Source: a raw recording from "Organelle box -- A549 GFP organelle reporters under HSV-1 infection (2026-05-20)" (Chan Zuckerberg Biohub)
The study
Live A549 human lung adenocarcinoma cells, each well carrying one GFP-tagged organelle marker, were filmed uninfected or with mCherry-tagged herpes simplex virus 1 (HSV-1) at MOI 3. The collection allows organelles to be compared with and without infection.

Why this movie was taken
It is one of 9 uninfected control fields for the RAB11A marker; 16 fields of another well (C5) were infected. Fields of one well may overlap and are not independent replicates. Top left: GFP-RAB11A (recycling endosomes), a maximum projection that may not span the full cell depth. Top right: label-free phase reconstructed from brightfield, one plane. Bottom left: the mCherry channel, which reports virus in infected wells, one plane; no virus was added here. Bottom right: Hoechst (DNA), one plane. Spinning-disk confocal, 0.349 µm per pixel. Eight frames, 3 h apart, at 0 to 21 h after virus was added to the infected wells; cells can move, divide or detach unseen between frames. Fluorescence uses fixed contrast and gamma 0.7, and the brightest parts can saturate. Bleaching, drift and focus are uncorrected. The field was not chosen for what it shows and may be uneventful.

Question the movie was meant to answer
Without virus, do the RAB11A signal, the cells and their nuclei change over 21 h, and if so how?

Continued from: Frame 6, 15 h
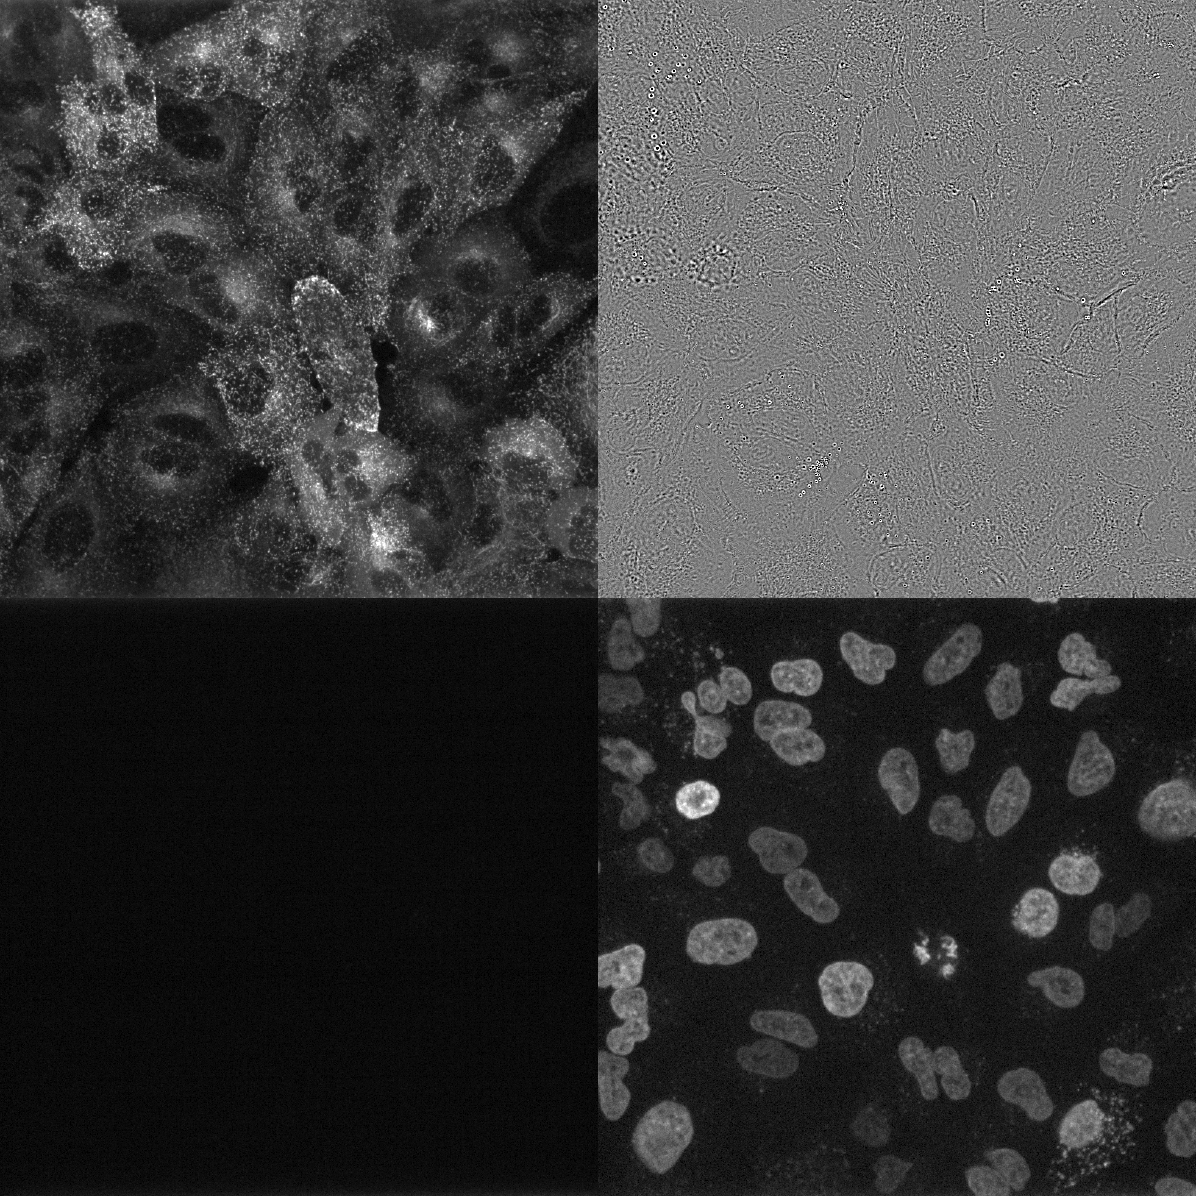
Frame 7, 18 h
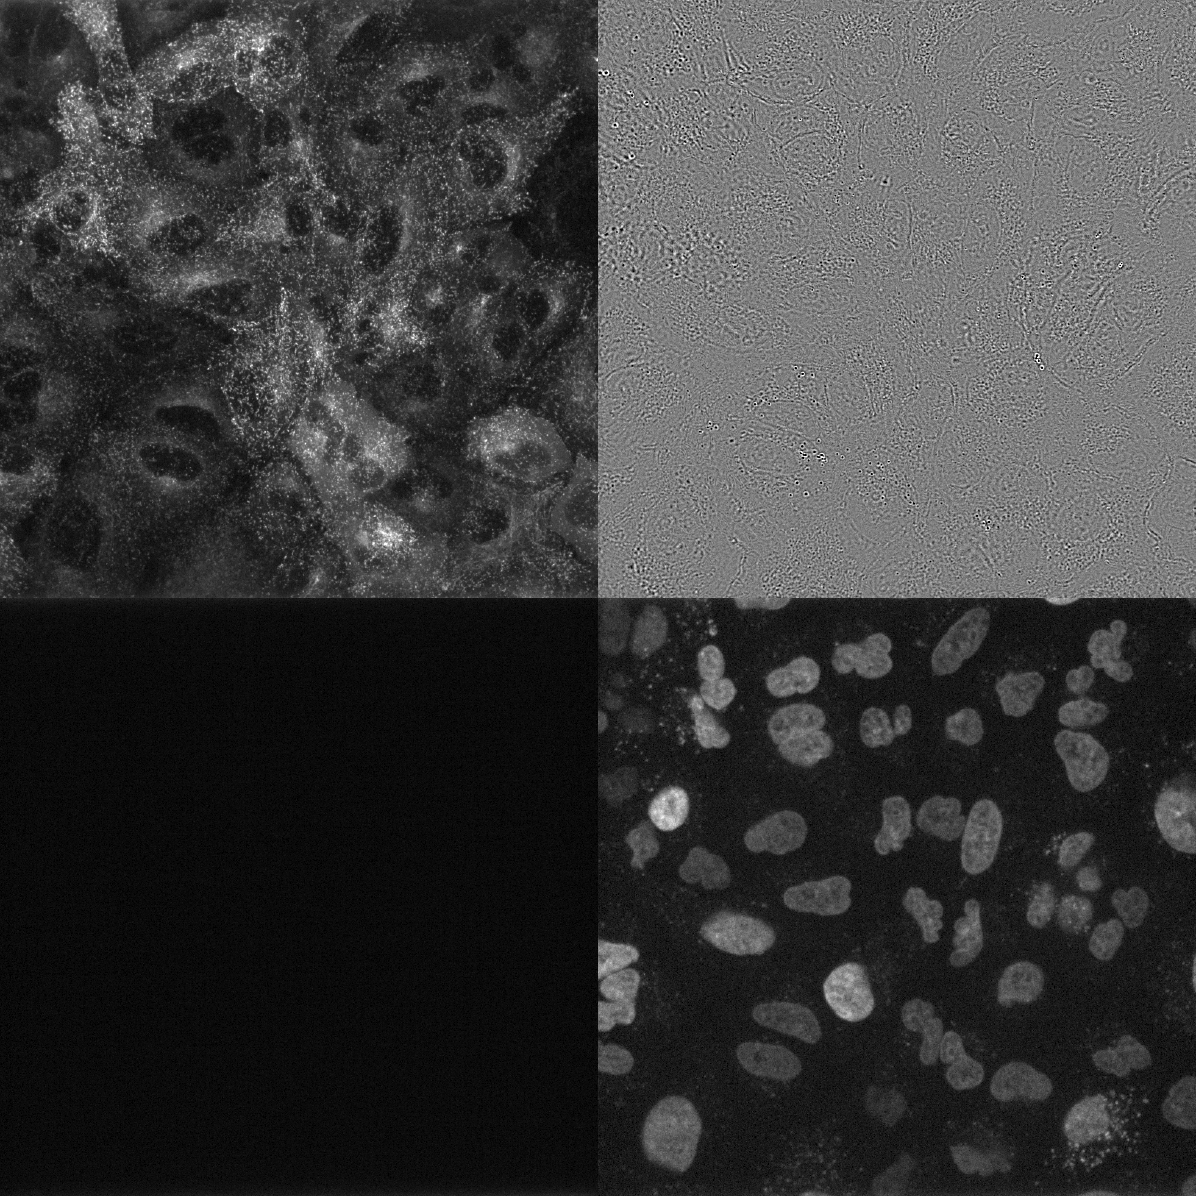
The elongated mitotic cell has probably divided, and the sheet has closed almost all of its remaining gaps. Two lobed interphase nuclei flank the site of the clumped chromatin, so anaphase or a tilted prometaphase fits better than apoptotic fragmentation, though their irregular outlines leave minor segregation errors possible. The bright RAB11A end caps are gone, and puncta spread through the surrounding area with dense clusters nearby. The daughters have probably rebuilt interphase endosome stores and reattached, closing the slits left when the mother retracted, although cell boundaries are too unclear to assign each cluster.

To the right, four smaller, dimmer nuclei occupy the place of two large, bright ones, and the long-lived RAB11A focus there has weakened into several smaller ones. Both cells probably passed through mitosis unseen. Their summed Hoechst signal is less than half the mothers', although daughters together should keep the mother's DNA, so some nuclei probably lie partly outside the Hoechst plane and dimness here does not measure DNA content. Hoechst specks remain beside some of the presumed daughters. In the upper centre, an oval nucleus has probably divided unseen: a smaller lobed nucleus lies near its place and a touching pair of small bodies lies above, perhaps one daughter with a split nucleus. Near-confluence has therefore not stopped proliferation, and mCherry stays blank.

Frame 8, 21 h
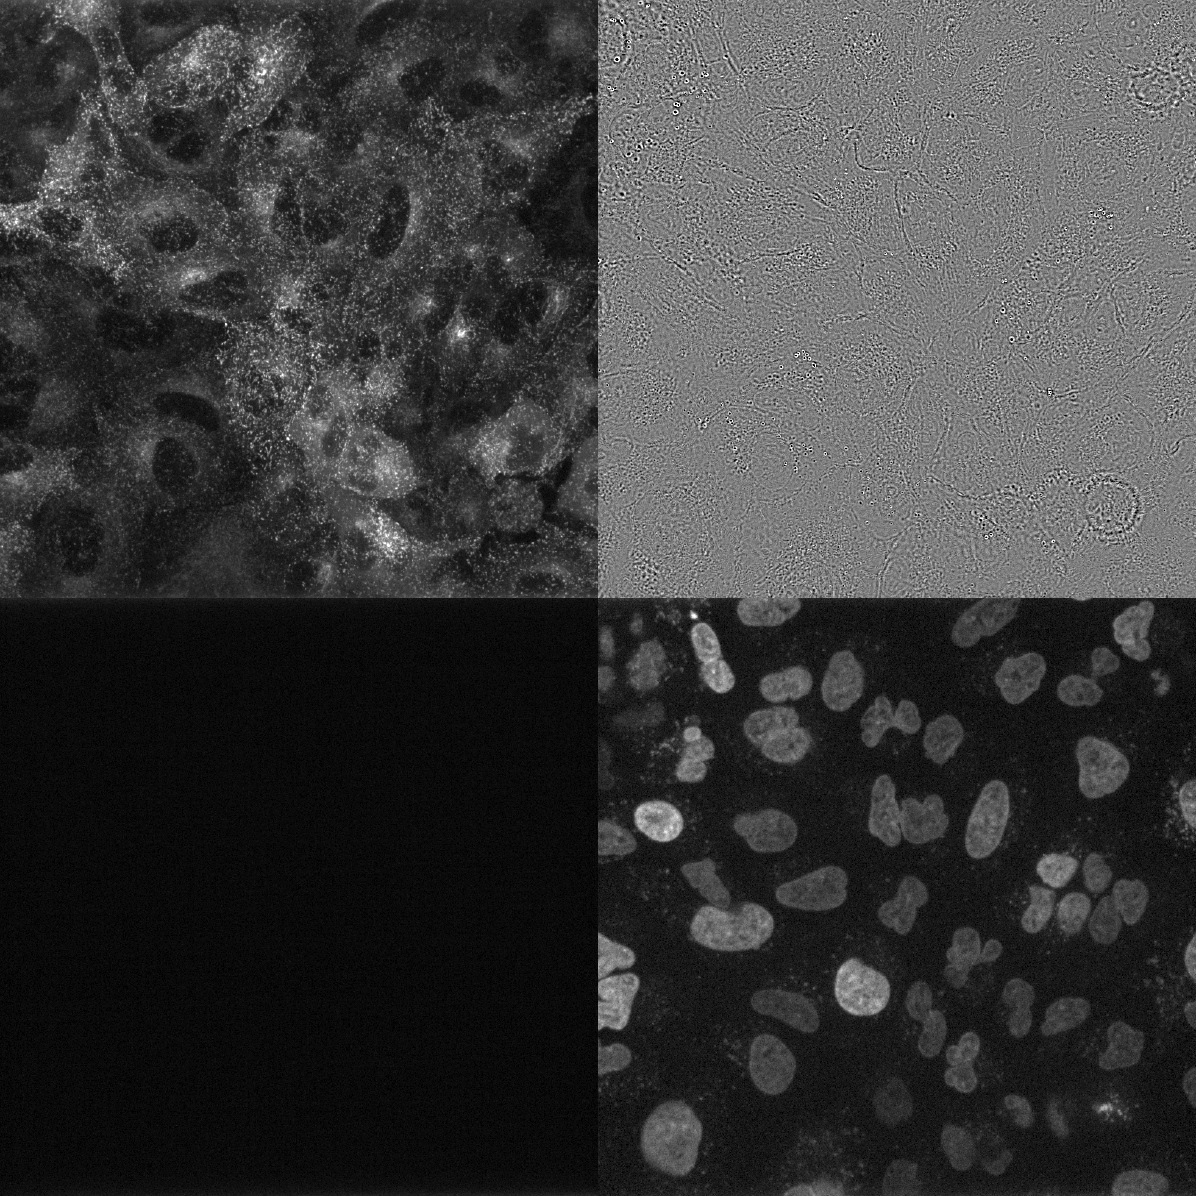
The sheet is still remodelling as nuclei recover from division and, near the lower right, one cell rounds up. That cell, probably the one whose nucleus was ringed with Hoechst specks, has pulled away from its neighbours and opened dark slits. Its RAB11A puncta are scattered and its specks gathered, and phase confirms a rounded body. No nucleus or chromosome plate is in focus there, so mitosis outside the Hoechst plane and injury both remain possible. Another rounded body near the upper right holds only a small, irregular Hoechst remnant and no distinct RAB11A, perhaps a dying cell or a detached one settled on the sheet.

The clumped mitotic cell's presumed daughters have moved apart, from about 17 to 27 µm; one now has a small satellite body, which strengthens the case for a minor segregation error. Above and beside the rounding cell, two pairs of smaller nuclei replace two larger ones, suggesting more unseen divisions. Among the four nuclei clustered to the right, a compact RAB11A focus again stands out close to where one lay from 0 to 15 h. It probably marks a recycling store near a centrosome, rebuilt after the division there.

Across 21 h without virus, RAB11A mainly followed spreading, contact and division. mCherry stays blank.

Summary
A549 cells spread, contact one another and divide, and their RAB11A-marked recycling endosomes rearrange with each state. At 0 h the sheet was patchy, and one margin cell held a dense RAB11A patch facing open space. From 3 to 9 h, cells crawled into the gaps with RAB11A-rich fronts. After meeting the opposite sheet, RAB11A lay dispersed or near the nucleus, which suggests that contact redirected recycling from the front. Bare area fell from about 29% of the field to 7% at 9 h, 2% at 12 h and under 1% from 15 h.

Division continued throughout. Compact chromatin pairs at 0 h became interphase nuclei by 3 h. A metaphase cell at 9 h had evenly dispersed RAB11A, while a late-mitotic pair then held it densely along its facing edges. The cell that had crawled into the gap was in metaphase at 12 h, with scattered puncta and a bright rim; by 15 h two small nuclei lay in a spread, RAB11A-rich area. Another mitotic cell, seen at 15 h with RAB11A caps at both ends, probably divided by 18 h. At 21 h one cell had rounded up and another was perhaps dying. RAB11A probably supplied membrane to moving edges and separating daughters, but this movie doesn't show its cargo or delivery.

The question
The movie answers it partly. The cells and nuclei clearly change without virus: the gaps close and visible nuclei rise from roughly 40 to just over 60, by approximate count including edge nuclei. Division probably explains much of this, but immigration may contribute. Later nuclei are smaller, and median in-plane Hoechst intensity falls by about half. Total Hoechst did not rise with nuclear number, so dye sharing, bleaching or focus add to any effect of division. RAB11A changes place within individual cells (3–6 h at fronts, 9–18 h in mitosis), but I see no shared, one-way redistribution. Mean GFP over the whole field rose about 14% as cells filled it, while GFP per covered area fell about 17%, so cover explains the rise; bleaching and focus could affect both values. Two other fields of this well also closed their gaps (about 30% bare to 1% or less) and gained nuclei, though they are not independent replicates. In the one infected field examined, bare area instead grew from 29% to 62%, with mCherry appearing by 6 h. mCherry stays blank here in every frame.

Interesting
1. Mitotic RAB11A differs between cells. The 12 h metaphase rim was about 1.6 times the interior, the 9 h metaphase cell had none, and the 15 h cell had end caps. In a second field of this well, one of four plate-bearing cells had a strong bright edge. Rounding alone therefore does not explain it; mitotic stage, retained adhesion or the amount of RAB11A at the plasma membrane could. I am fairly sure of the difference and unsure of its cause. Minute-scale z-stacks with membrane and microtubule markers would test this.

2. The rounding cell at 21 h is probably the one whose nucleus was surrounded by Hoechst specks from 0 h. Dye-loaded lysosomes, engulfed DNA or light-induced stress could precede injury, but mitosis remains possible. Confidence is low, as this is one cell. LysoTracker, a death dye, a DNA antibody and dye-free or reduced-light controls would separate these.

3. Several presumed daughters have lobed nuclei, and some have satellite bodies. This could reflect segregation errors, although lobes and satellites already existed at 0 h. Strong illumination can itself delay chromosome alignment and prolong mitosis (PMC10620154). Confidence is moderate for the shapes and low for the cause. Fast histone imaging, with lamin and centromere staining and a Hoechst-free control, would test it.

4. At 6 and 9 h one RAB11A focus beside a nucleus carried a thin line about 5 µm long, replaced by fine filaments around the focus at 12 h. A membrane tubule or a primary cilium lost before the later division would both fit. Confidence is high for the line and low for its identity. Staining for acetylated tubulin or ARL13B would tell them apart.

